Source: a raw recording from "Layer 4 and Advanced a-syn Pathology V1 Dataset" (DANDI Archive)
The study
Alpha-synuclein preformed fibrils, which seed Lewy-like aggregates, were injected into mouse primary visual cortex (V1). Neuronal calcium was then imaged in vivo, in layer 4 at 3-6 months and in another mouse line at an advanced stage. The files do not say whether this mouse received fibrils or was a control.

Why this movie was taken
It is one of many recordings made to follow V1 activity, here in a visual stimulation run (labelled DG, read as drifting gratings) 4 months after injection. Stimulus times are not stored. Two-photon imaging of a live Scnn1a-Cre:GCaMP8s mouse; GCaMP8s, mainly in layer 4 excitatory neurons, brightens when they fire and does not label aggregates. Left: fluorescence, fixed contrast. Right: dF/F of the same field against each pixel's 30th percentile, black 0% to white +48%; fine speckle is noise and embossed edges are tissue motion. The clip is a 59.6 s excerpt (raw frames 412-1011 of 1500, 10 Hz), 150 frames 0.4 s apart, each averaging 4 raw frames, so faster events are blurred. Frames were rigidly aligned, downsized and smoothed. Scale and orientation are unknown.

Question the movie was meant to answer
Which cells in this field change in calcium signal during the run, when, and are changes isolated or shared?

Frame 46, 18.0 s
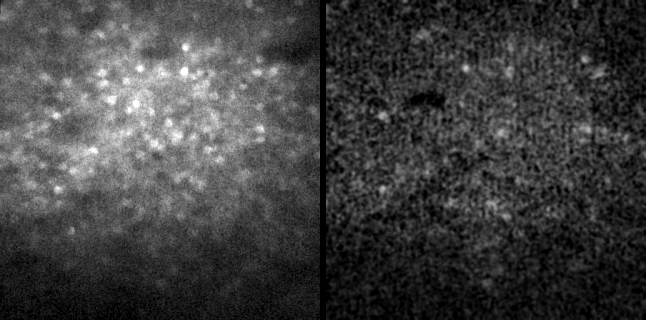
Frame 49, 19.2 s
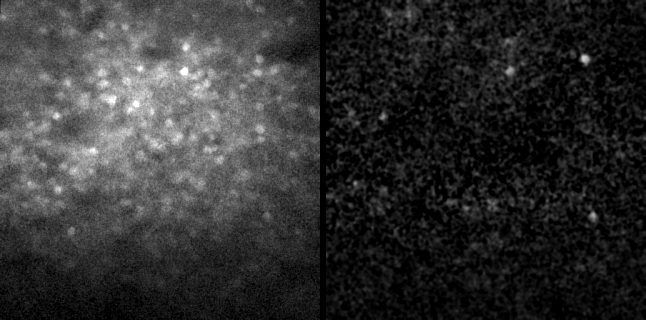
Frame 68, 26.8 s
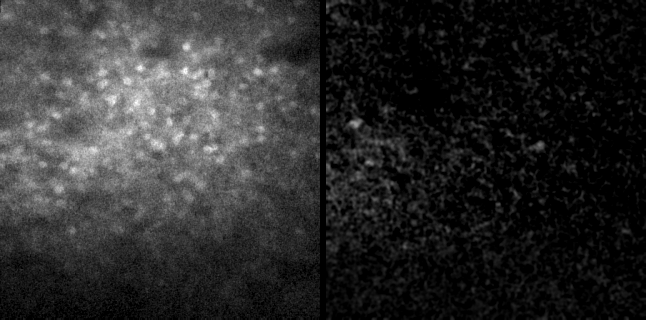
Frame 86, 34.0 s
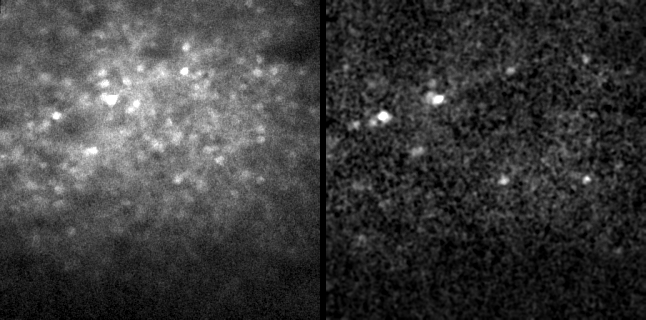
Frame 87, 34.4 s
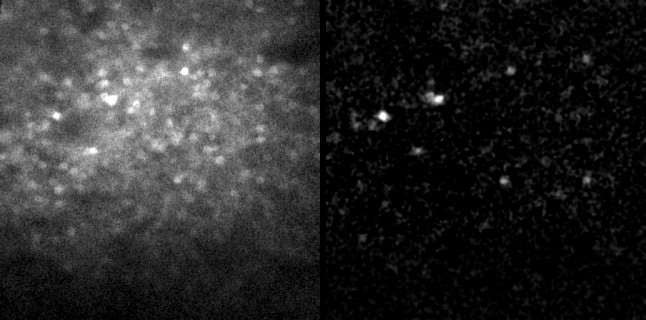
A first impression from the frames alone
A possible anti-phase neuron: above baseline in the lows, dark in some swells. A small, partly hollow soma seems to remain above its own baseline in field-wide lows at 16.8, 20.4, 25.2 and 30.4 s. A dark spot lies at about the same place when the field is raised at 22.0 and 57.6 s. This could be a cell released between stimuli, or one suppressed during them. The main alternatives are a bright soma that simply gains less from out-of-focus neuropil, or a small focal shift tied to the swell that moves it out of plane. The focal explanation would matter too, because it would put a motion component into the swells that in-plane registration misses. The hollow form fits normal nuclear exclusion of GCaMP.

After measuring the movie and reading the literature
Supposed anti-phase neuron actually rises with the field
A neuron that seemed to light up when the rest of the field went dim actually brightens together with its surroundings, slightly early; it looked opposite in a few frames because its brief rises, and possibly slight changes of focus, did not line up exactly with the field.

Tests that could not be run come first: there are no stimulus times, no structural channel, no z-stack and no injection status, and the same cell was not found in the two same-mouse movies. The cause of the swells is therefore untested.

The first reader saw one hollow neuron that glows when the field is dim and goes dark when it is bright. The frames do show this. The ring is the brighter patch at 16.8, 20.4, 25.2 and 30.4 s and lies in a darker patch at 22.0 and 57.6 s. But in the dark frames it is at its own baseline (+0.3, -1.8%), which the display paints black, and two of the four bright frames are only +1 to +3%.

Over the whole clip this one cell is in phase. Its raw trace follows the field (r=+0.67) and is about 22 degrees away at the 4 s rhythm. It is up at 15 of 16 field peaks and down at 12 of 16 troughs, and positive in both halves. None of 205 somata here has a negative raw correlation, and none in five other movies is below -0.2. A planted 5% anti-phase part would have been seen. This meets the reader's own refutation condition.

Some measurements lean the other way. After neuropil subtraction the cell is on the opposite side of its mean in 18 of 32 extrema (median cell 11; 16 of 205 reach 18), so it does fit the swells less well than most. On the six named frames it ranks second of 205, although 41 of 205 cells reach that value if allowed their own best frames. Its fractional gain on neuropil is low (0.82, median 0.97).

The mismatch is one of timing. Its subtracted signal leads the field by 0.4-0.8 s, the strongest lead of 205; at 16.8 s it has risen while neuropil is still low. Part of this may be optical: a focus/blur proxy taken away from the cell correlates with it more than with any other cell (r=0.58), leads the swells weakly, and removing it lowers the lead from 0.36 to 0.21. It does not remove the frame pattern, and may contain neural signal.

Processing could contribute. The clipped 30th-percentile dF/F creates the black spots, and four-frame averaging blurs onsets; averaging over 0.4 s cannot by itself reverse a 4 s rhythm (inference). The excerpt is 40% of the run, so the rest is unknown.

Nearest opened paper: FISSA, on neuropil contamination and negative subtraction artefacts; cells missing reliable neuropil responses and axial-motion correlations are also known. Nothing is left as new for an anti-phase neuron.

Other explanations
1. Released between stimuli or suppressed by them: about 3%. Against: all whole-clip measures above. For: subtracted signal is on the wrong side in 18 of 32 extrema, and a subtraction weight of 1.4 gives r=-0.15. Decisive test, a stimulus-aligned average, cannot be run.

2. Focal or blur change around swells: about 15% as main cause of the mismatch, and likely a contributor. For: proxy r=0.58, highest of 205; proxy is above average at all four named lows (z +1.04, +1.10, +0.37, +0.83); proxy itself leads the swells (r=0.31-0.33 at 0.4-0.8 s; no significance test run). Against: zero-lag relation to swells weak (r=0.17); removing it leaves the six frame values (+7 to +16 in lows, -5 to -13 in highs). The proxy may include neural signal. A z-stack or structural channel is needed and absent.

3. Lower neuropil gain: contributes. Fractional gain 0.82, median 0.97, only 7 of 205 cells lower. Brightness is not the reason: the 20 brightest cells have median 0.97. Cannot by itself explain the raw rise at 16.8 s.

4. In-plane motion: about 1%. Residual shift at most 0.55 px; dx, dy r within 0.05 of zero. Shift magnitude gives r=-0.26, which fits some blur.

5. Different pixels dark and bright: partly true at 22.0 s.

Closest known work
Nearest opened: PMC5823956 (FISSA; passages). Same: out-of-focus neuropil contaminates soma signals, and subtraction can give negative artefacts. Differs: a method paper; here the appearance arises in a clipped dF/F display of one cell. Nothing new is left for an anti-phase claim.

PMC5519560 (opened, passages). Same: grating-driven neuropil in mouse V1 is coherent and more reliable than neighbouring cells. Differs: layer 2/3, OGB and GCaMP6s, no fibrils.

PMC7318612 (opened, passages). Same: axial motion in V1 makes spurious positive or negative correlations. Differs: synapses, with a structural channel.

PMC8643497 (opened, passages). Same: a-syn fibril model with two-photon calcium imaging. Differs: S1, striatal seeding; no anti-phase cell in the passages read.

PMC5955878 (not opened; abstract only): cells and neuropil in V1 seizures, a lead only.

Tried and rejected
- Anti-phase on raw and subtracted traces, subtraction weights 0.5-1.4, quintiles, lags within 2 s, halves and thirds: rejected. Zero-lag subtracted r is near zero in the first half (0.04) and 0.30 in the second.
- 4 s fold: in phase.
- ROI size, annulus, re-registration: no change.
- In-plane shift: no relation to dx or dy.
- My first view that focus is unrelated to swells: true only at zero lag; the proxy leads them. Focus rival raised from about 5% to 15%.
- Raw sharpness vs field r=0.84: disappears at zero lag after brightness normalisation (r=-0.04).
- Blur control: 1 px blur lowers contrast by 8%, so the proxy can detect blur.
- Same cell in same-mouse movies: one call failed on a software argument; the repeat found no match.

